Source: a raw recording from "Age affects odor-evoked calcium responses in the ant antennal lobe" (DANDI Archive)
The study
The authors image calcium in the antennal lobe of living clonal raider ants (Ooceraea biroi) given general odorants or alarm pheromones, and ask whether odour coding differs between young, nurse-like ants (about two weeks old) and older, forager-like ants (about two months old).

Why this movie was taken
It is one of many recordings made for that comparison, not chosen for what it shows. A 16-day-old worker receives the alarm pheromone 4-methyl-3-heptanone (48% in paraffin oil), triggered from 2.4 to 7.4 s. GCaMP6s is in Orco-positive olfactory sensory neurons and reports calcium in their axons in the glomeruli. Right antennal lobe; up is lateral, right is anterior, though the picture may be rotated or mirrored. Two-photon; 40 volumes, 1.21 s apart, 0 to 47.18 s; 0.385 µm per pixel. Top row: mean of 4 planes 25-70 µm deep; bottom: mean of 4 planes 85-130 µm deep. Left: fluorescence; right: dF/F against the first 3 volumes (dark grey none, brighter a rise, black a fall). Only 8 of 33 planes are used, so some glomeruli are missed. Planes are aligned in x and y only: depth shifts can give flicker or lobe-wide mottling, and bleaching slow dimming.

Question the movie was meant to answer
Does calcium in the glomeruli change around the odour delivery and, if so, where, when and for how long?

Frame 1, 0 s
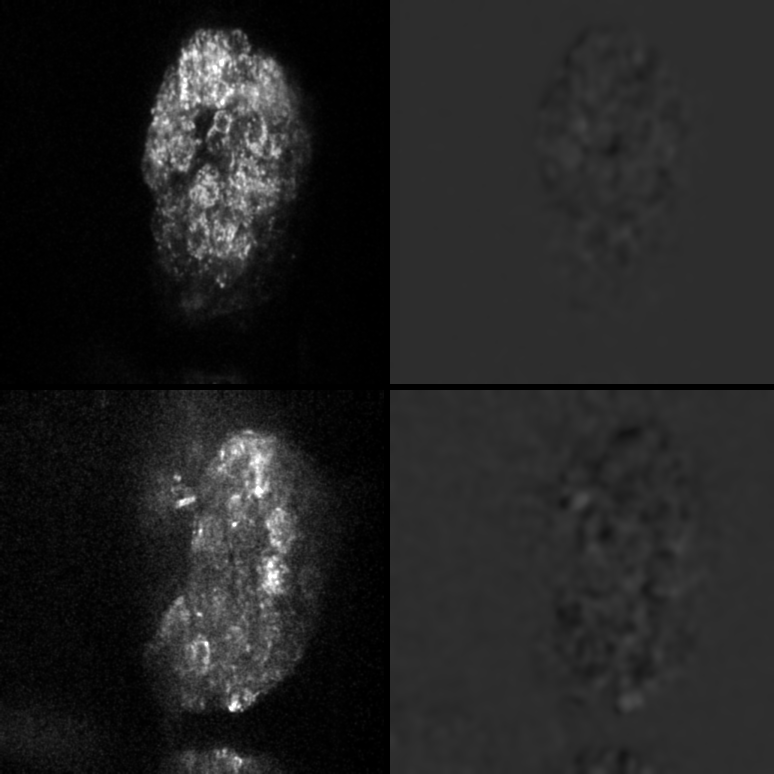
The antennal lobe is the ant's first olfactory relay. Sensory neurons in the antenna each typically express one odorant receptor together with the co-receptor Orco, and axons of neurons sharing a receptor converge on one glomerulus, where they contact projection neurons and local interneurons. Clonal raider ants have roughly 500 glomeruli. When an odorant opens the receptor-Orco channels, the neurons spike and calcium enters their terminals, so GCaMP6s here reports the input to the lobe, not its output. The experiment asks which glomeruli the alarm pheromone recruits in this 16-day-old worker, and for how long.

Before the odour, the terminals are at rest. Their baseline GCaMP6s already outlines packed glomeruli, some as bright rims around dimmer cores, probably because sensory axons end mainly in the outer shell, as in other Hymenoptera. The brighter glomeruli in the deep planes may hold more axons, reporter or resting calcium; brightness alone cannot separate these. The fluorescent patch beyond the medial edge may belong to the opposite lobe.

No glomerulus stands out in dF/F. Only faint mottling and small spots at the deep lobe's margins appear, most likely noise or slight movement; since this volume is part of its own baseline, near-zero values are expected.

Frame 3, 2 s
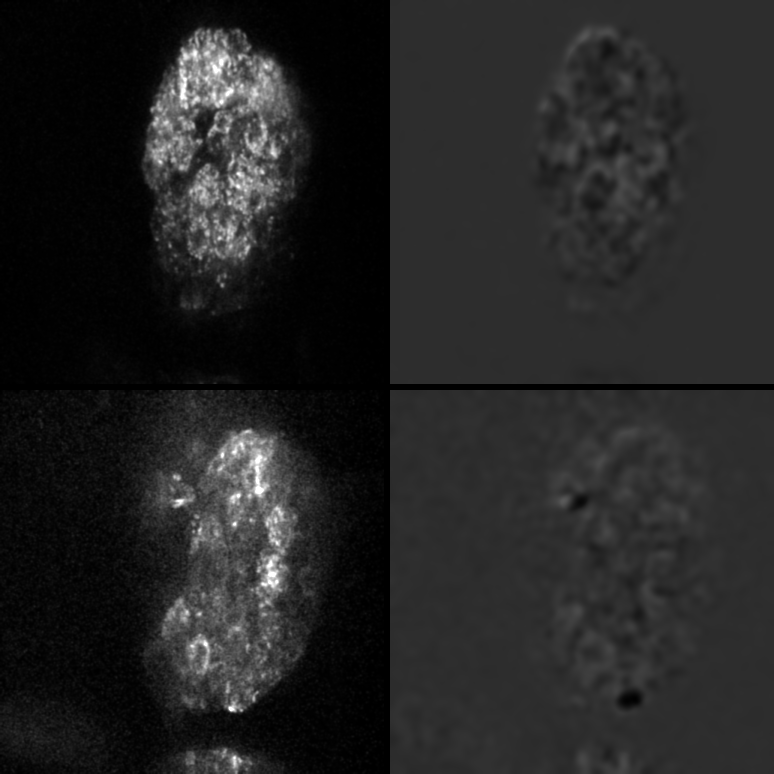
The sensory axons still show no odour response, as expected: this volume falls at the trigger, and the pheromone must still travel to the antenna, cross the cuticle pores and open the receptor channels before GCaMP6s, a slow indicator, can rise. No glomerulus brightens as a whole in either depth range.

The mottling in the superficial lobe mixes small rises and falls and changes from one volume to the next. Several glomerular rims look sharper at 1 s and less distinct now, which suggests that the tissue moved slightly in depth, perhaps with haemolymph pulsation or muscle activity, rather than that calcium changed. The two compact falls at the deep lobe's margins lie on bright puncta, where a small shift costs much signal, so they are probably not inhibition.

This volume is the last of the baseline, so its mottling shows how much flicker a real response must exceed: it should fill a whole glomerulus and persist across volumes.

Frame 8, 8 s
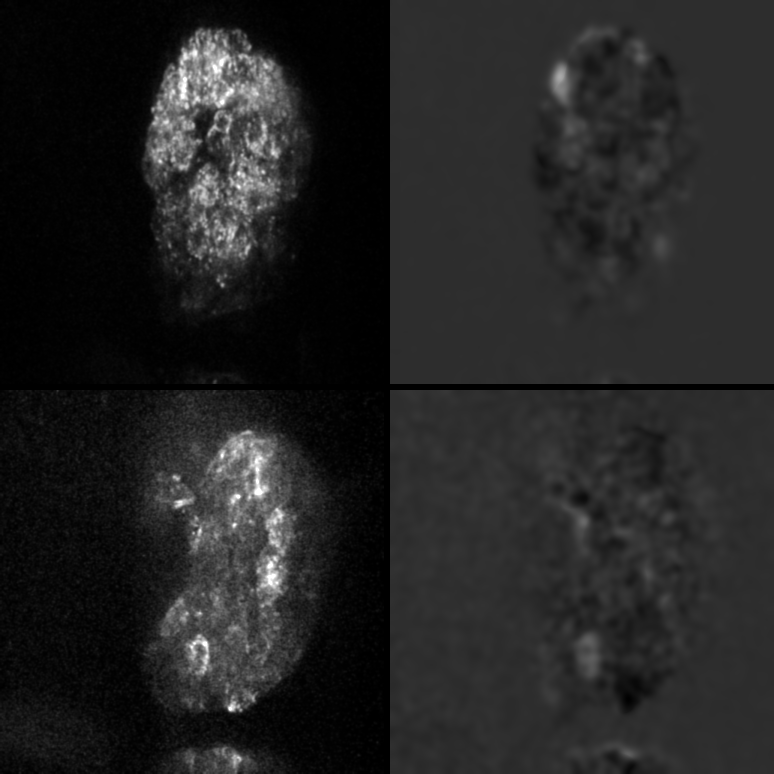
The alarm pheromone has now reached the antenna and is driving a few sensory neuron classes while most of the lobe stays near baseline. Calcium rises in a superficial glomerulus at the posterior-lateral edge (if the stated orientation holds). At 5 s there is at most a hint there, no larger than the mottling; the rise is clear at 6 s and stronger by 8 s. A superficial glomerulus toward the anterior-medial side follows about one volume later. Its dF/F spot looks weak because its resting axons are dim and dim tissue is damped in this display, but its own fluorescence has risen by more than half at 8 s. The ring-shaped deep glomerulus near the medial-posterior end exceeds its baseline flicker from 7 s, by only about 15%. The rises fill compact, glomerulus-sized areas and persist, unlike the baseline mottling.

Onset some 3-4 s after the trigger probably reflects mostly odour travel, plus slow indicator kinetics. Calcium has not begun to fall although the trigger ended at 7.4 s, so pheromone probably still occupies receptors. Different odour sensitivities could explain the unequal timing.

A thin streak on the deep posterior margin is less certain. It could be axons or the edge of a glomerulus, but it borders shifting bright puncta. The deep medial fall remains more consistent with movement than inhibition.

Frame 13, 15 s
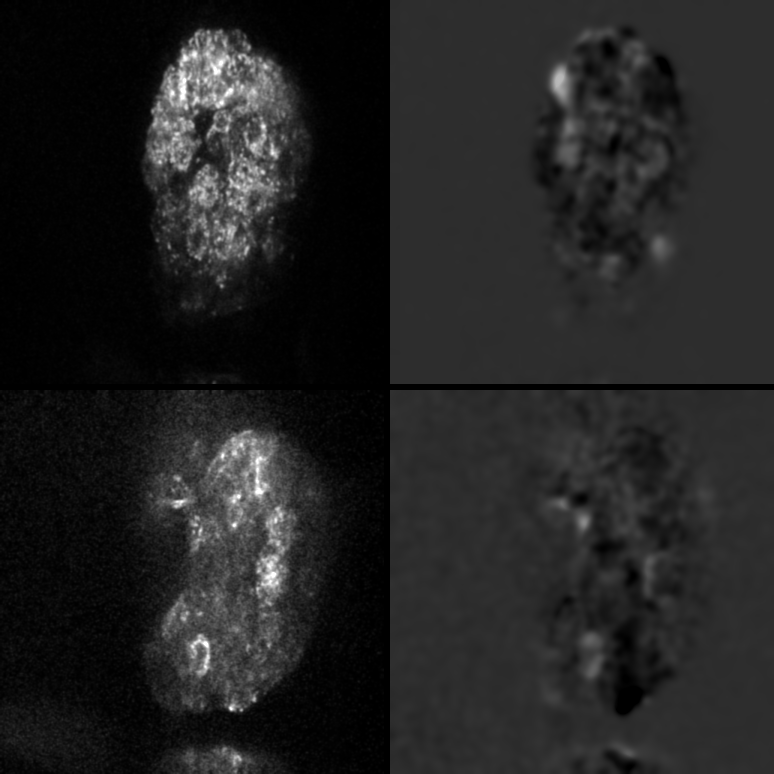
The pheromone-sensitive axons keep their calcium high more than 7 s after the trigger ended. The posterior-lateral superficial glomerulus is not merely holding: it climbs slowly beyond its 8 s level, until by 15 s its fluorescence is about twice its baseline. GCaMP6s decay alone cannot explain calcium that still rises, so these neurons are probably still firing, driven by pheromone lingering in the airstream, on the antenna or at the receptors.

The anterior-medial glomerulus stays in place in every volume and climbs until about 12 s, then levels off. From its dim resting level it more than doubles, so as a fraction of baseline its response is at least as large as that of the stronger-looking glomerulus. Its short lag could reflect a less sensitive or more slowly reached neuron class. A fainter patch just medial to the posterior-lateral glomerulus follows a similar course and may be a further response, but it barely exceeds the mottling and lies beside tissue that shifts in depth.

The deep ring glomerulus holds through 13 s, then looks weaker and patchier at 15 s. This could be early decay, but mottling increases across the lobe in the same volume, so a depth shift is equally likely. Drift would also explain the streak breaking into two spots and the deepening medial fall over bright puncta. Most other glomeruli show no clear response.

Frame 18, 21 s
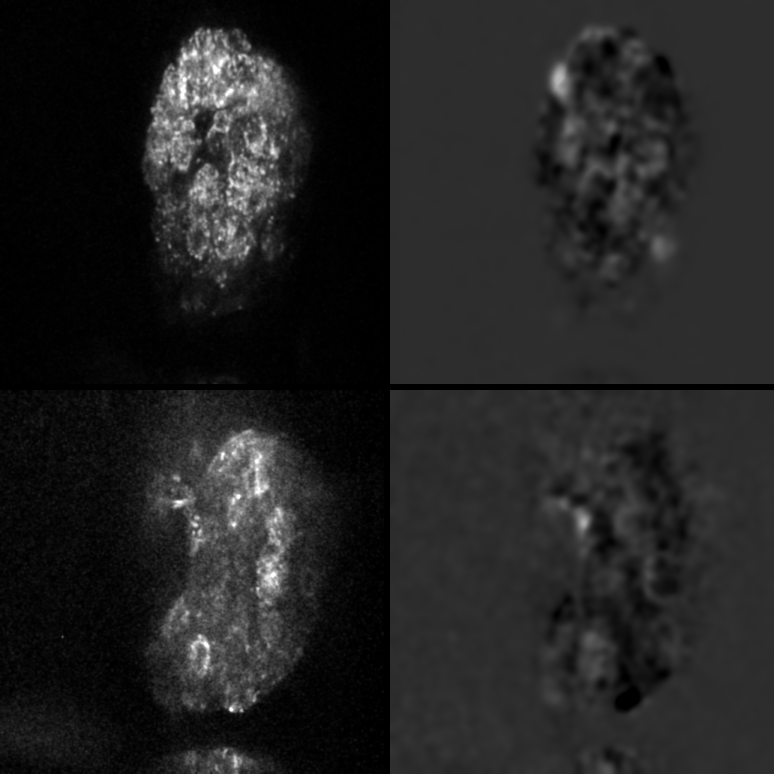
The same few sensory neuron classes still hold their axonal calcium up more than 13 s after the trigger ended. The posterior-lateral superficial glomerulus is only slightly dimmer than at 15 s, if at all, and the anterior-medial one stays on its plateau. Such slow decline favours continued receptor drive by lingering pheromone. Local interneurons inhibit sensory terminals in flies and sharpen the offset of their responses (PMC4994068); if they do so here, they have not shut this input down.

The deep ring glomerulus fills out again from 16 s and is still raised at 19 s, so the patchiness at 15 s was not a loss of its input. It is a little below its 12 s level and looks fainter at 21 s, within its own flicker.

The patch medial to the strongest glomerulus keeps its level, but shifting neighbours now run into it, so a weak response and displacement cannot be told apart there. One compact spot persists on the deep posterior margin. Bright puncta there change shape and position, so it is more likely displaced tissue than a responding glomerulus edge. Patchy darkening elsewhere fits drift and bleaching better than widespread inhibition.

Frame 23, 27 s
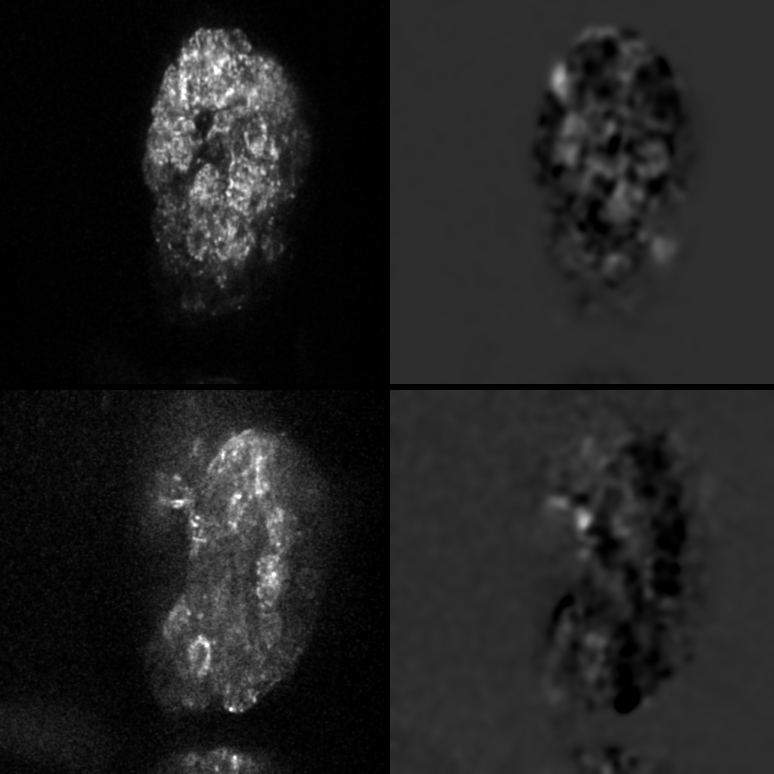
The pheromone-driven input is probably starting to wane, almost 20 s after the trigger ended. Axonal calcium in the posterior-lateral superficial glomerulus is modestly lower than at 21 s but still clearly raised, and the anterior-medial glomerulus loses a similar share, roughly a tenth, of its response. The two channels therefore decline together. The superficial lobe as a whole dims by only a few per cent, too little for bleaching to explain the change. Gradual odour clearance or receptor adaptation could, with depth shifts adding scatter.

The deep ring glomerulus is now faint and patchy in dF/F, though its baseline ring stays distinct. It may be decaying too, but it flickers between volumes and dark bands are spreading around it.

The anterior side of the deep lobe darkens progressively, while a glomerular outline near the posterior-medial edge becomes clearer in the fluorescence. Tissue drifting in depth explains both better than inhibition. The deep posterior spot sits beside equally persistent falls, so displacement now seems likelier there than calcium. Broader superficial patches, paired with dark neighbours, are similarly doubtful as late responses.

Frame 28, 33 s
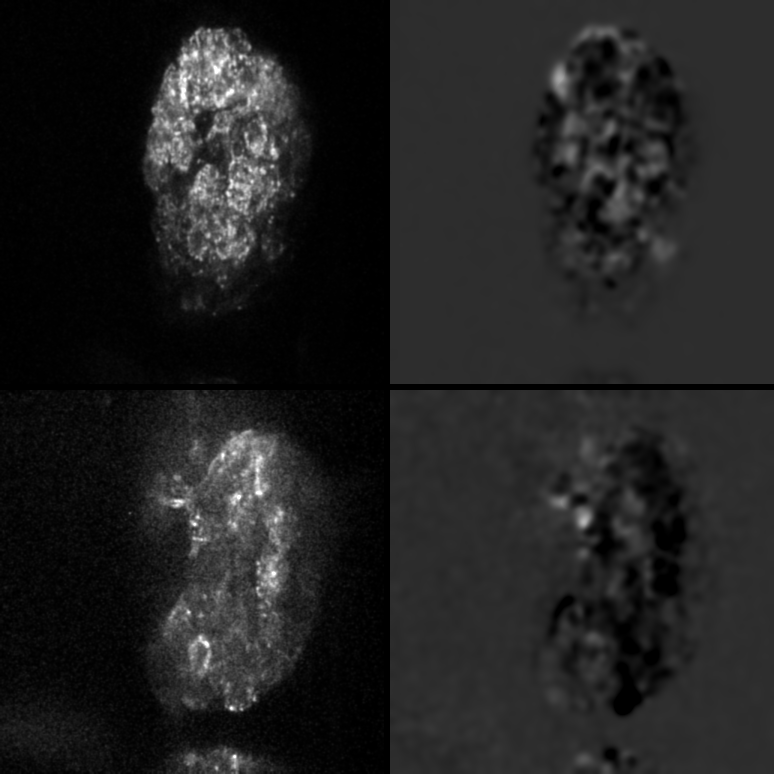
The pheromone-driven input is fading slowly but has not ended, some 25 s after the trigger closed. Axonal calcium in the posterior-lateral superficial glomerulus is a little lower than at 27 s and still stands well above its neighbours. The anterior-medial one falls more, volume after volume, losing about a fifth of its response between 27 and 33 s, so this is decline rather than flicker. Since both are declining, a shared cause such as odour clearing from the antenna becomes more plausible; adaptation cannot be excluded, and drift may distort the rates.

The deep ring glomerulus fills out again as a faint oval from 28 to 30 s, then weakens by 33 s. Its faintness at 27 s was therefore not proof of steady decay; some input may persist beneath the depth flicker.

No new glomerulus is convincingly recruited. Near the deep posterior-medial edge, a dark arc borders a faint rise, a pairing that fits a displaced glomerular rim better than inhibition.

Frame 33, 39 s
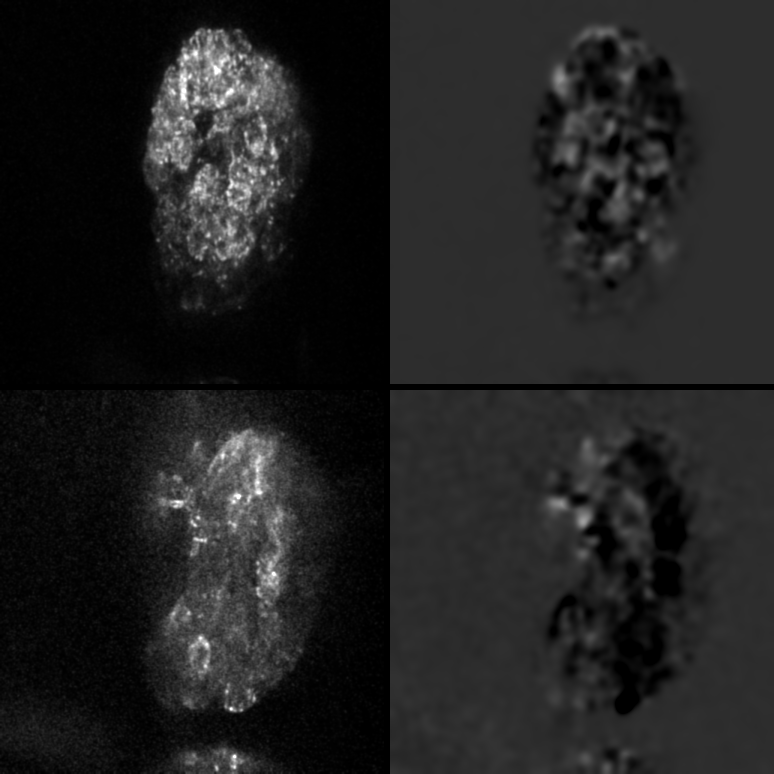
The pheromone-driven input keeps declining but is far from over, more than 30 s after the trigger closed. Axonal calcium in the posterior-lateral superficial glomerulus falls gradually from 33 to 39 s, yet it retains more than half of its peak rise and remains the strongest rise in the superficial lobe, above every doubtful patch. The anterior-medial glomerulus stays in place and fades faster, to less than half of its peak, although from a dim baseline it is still clearly raised. Both channels fading without an abrupt drop fits pheromone slowly leaving the antenna and receptors, with adaptation possibly contributing. Bleaching of a few per cent in this part of the lobe is too small to account for the loss.

The deep ring glomerulus is still a faint oval at 34 s, then breaks into patches by 39 s, although its resting ring remains distinct. Its input has probably waned too, but drift hides the time course: the falls along the anterior side of the deep lobe broaden, and the paired rises and falls at the posterior margin stay fixed in place. No new glomerulus is recruited.

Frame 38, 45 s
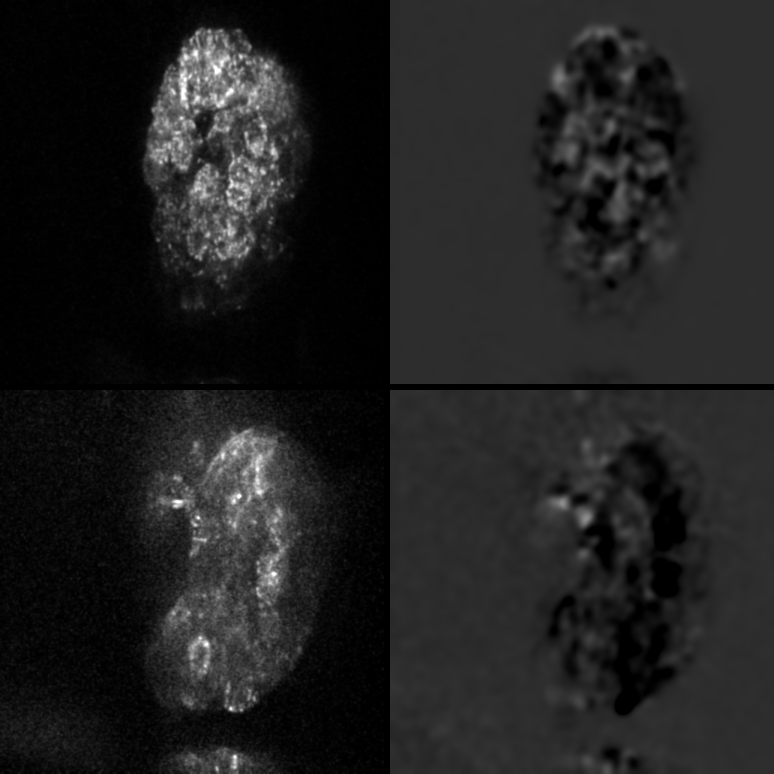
The pheromone-driven input continues to ebb but has not gone. Axonal calcium in the posterior-lateral superficial glomerulus falls a little further from 39 to 45 s and still keeps about half of its peak rise, more than any doubtful patch in the superficial lobe. The anterior-medial glomerulus has dropped to about a third of its peak and remains faintly visible at both 44 and 45 s. Neither is back at rest. Drift has altered the baseline and makes the exact remainder uncertain, but a little lingering pheromone is probably still driving them.

The deep ring glomerulus shows no coherent rise, although its resting ring stays distinct. At the deep posterior margin the falls barely change while the brightest spot dims. That spot alone could therefore pass for a fading response, but the puncta there have changed shape and position since the baseline, which still favours displaced tissue.

In the sampled planes, the pheromone therefore gave a sparse, long-lasting input: two superficial glomeruli and, less securely, one deep glomerulus. Other work in this ant also finds that alarm pheromones activate few glomeruli.

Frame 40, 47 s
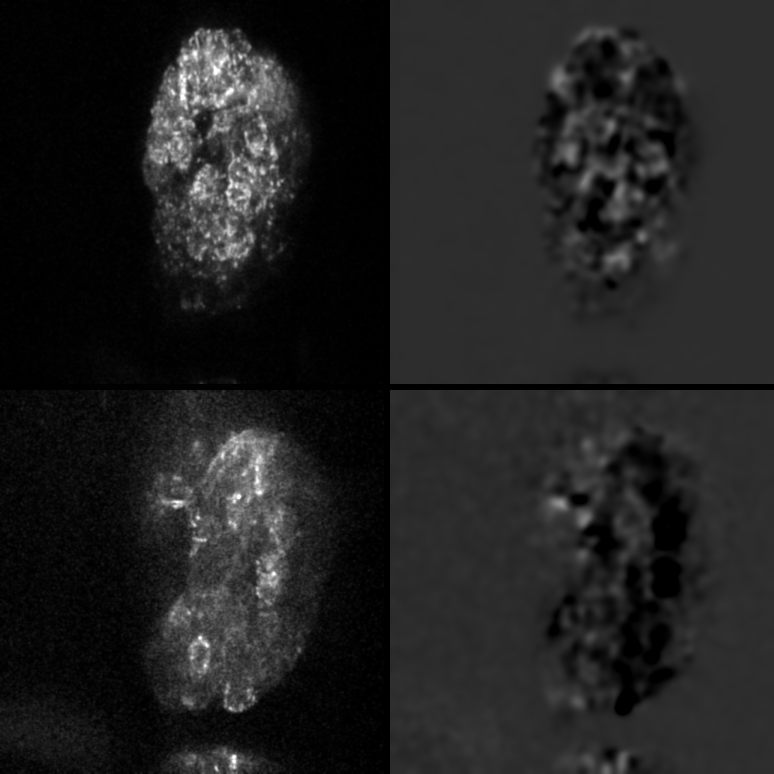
The sensory axons show no new event in the last two seconds, and the recording ends before the pheromone-driven input has returned to rest. The posterior-lateral superficial glomerulus still keeps about half of its peak rise. The anterior-medial one is similar at 45 and 46 s and barely visible at 47 s, so its slow decline probably continues, although that last step is within flicker. A patch just posterior to it, near the medial edge, brightens at 47 s, but one volume amid shifting mottling is not evidence of late recruitment. The deep ring glomerulus shows its resting ring and no coherent rise.

Over the whole trial, calcium input began about 3-4 s after the trigger, rose slowly to about 15 s, and waned gradually in a few glomeruli. In the strongest one it outlasted the trigger by the full 40 s left in the recording. That course fits prolonged receptor drive by lingering pheromone, but this single trial cannot separate odour clearance from adaptation, nor show a full return to rest. The broad deep falls remain better explained by drift and bleaching than by inhibition.

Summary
Odorant receptors with Orco drive spikes in antennal sensory neurons, and calcium then enters their axon terminals in the glomeruli. GCaMP6s therefore reports input to the antennal lobe, not its output. At 0-2 s the resting axons outlined packed glomeruli and none responded. By 6 s, 3-4 s after the trigger opened, calcium rose in a posterior-lateral superficial glomerulus. An anterior-medial superficial glomerulus followed about one volume later, and a deep ring-shaped one near the medial-posterior end rose weakly from 7 s. The posterior-lateral glomerulus climbed until about 15 s, roughly doubling its fluorescence. The anterior-medial one more than doubled from a dim baseline and levelled off from about 12 s. Both waned from about 21 s. At 47 s the first kept about half of its peak rise, the second about a quarter. The deep one flickered around a slow decline, was last a coherent oval at 34 s and was patchy by 39 s. Lingering pheromone probably prolonged the input. Most sampled glomeruli gave no convincing response, and spreading deep falls fit drift and bleaching.

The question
Partly. Calcium does change around odour delivery: sensory axons respond in two superficial glomeruli and, less securely, one deep glomerulus. The strongest rise is clear at 6 s, the other two by 8 s, and all persist after the trigger closes at 7.4 s. At 27 s both superficial responses remain at about four-fifths of their peaks, while the deep one is faint. At 39 s the posterior-lateral response still exceeds all other mottling, and it has not returned to rest at 47 s. The same ant's second pheromone trial again raises calcium at the posterior-lateral and anterior-medial sites and only weakly near the deep ring, while isopropanol excites most of its lobe, so the sparseness is not caused by unresponsive axons. Onset, sparseness and a duration beyond 40 s in one glomerulus are fairly clear. The return to rest and the deep time course are not. One ant, sampled in 8 planes, cannot show the full glomerular pattern or any age effect.

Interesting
1. The input to the strongest glomerulus outlasts a 5 s trigger by at least 40 s. Lingering odour, slow receptor deactivation or sustained firing could keep alarm information available. The persistence is fairly certain, its cause is not. Isopropanol responses in the same ant also last tens of seconds, so slow offset is not special to the pheromone and slow odour clearance is a strong candidate. Measuring odour with a photoionisation detector while recording from sensilla would separate these, as would a fast air purge.

2. The posterior-lateral glomerulus responds first and the anterior-medial one about a volume later, and the same order, with a lag of about two volumes, recurs in this ant's second pheromone trial. Receptors of different sensitivity could make recruitment order encode concentration or time since release. Confidence is moderate for the order and low for the explanation, since volumes are 1.2 s apart. A concentration series with repeated trials and faster imaging would test it.

3. Two bright deep glomeruli on the anterior side lose about a third of their signal from about 13 to 47 s, against about a tenth for the deep lobe as a whole, while the ring glomerulus stays distinct. Drift or bleaching is likeliest, but suppression of spontaneously active axons is possible, with low confidence. Paraffin-oil and no-odour trials, a calcium-insensitive reference fluorophore and full-stack alignment in depth would decide.

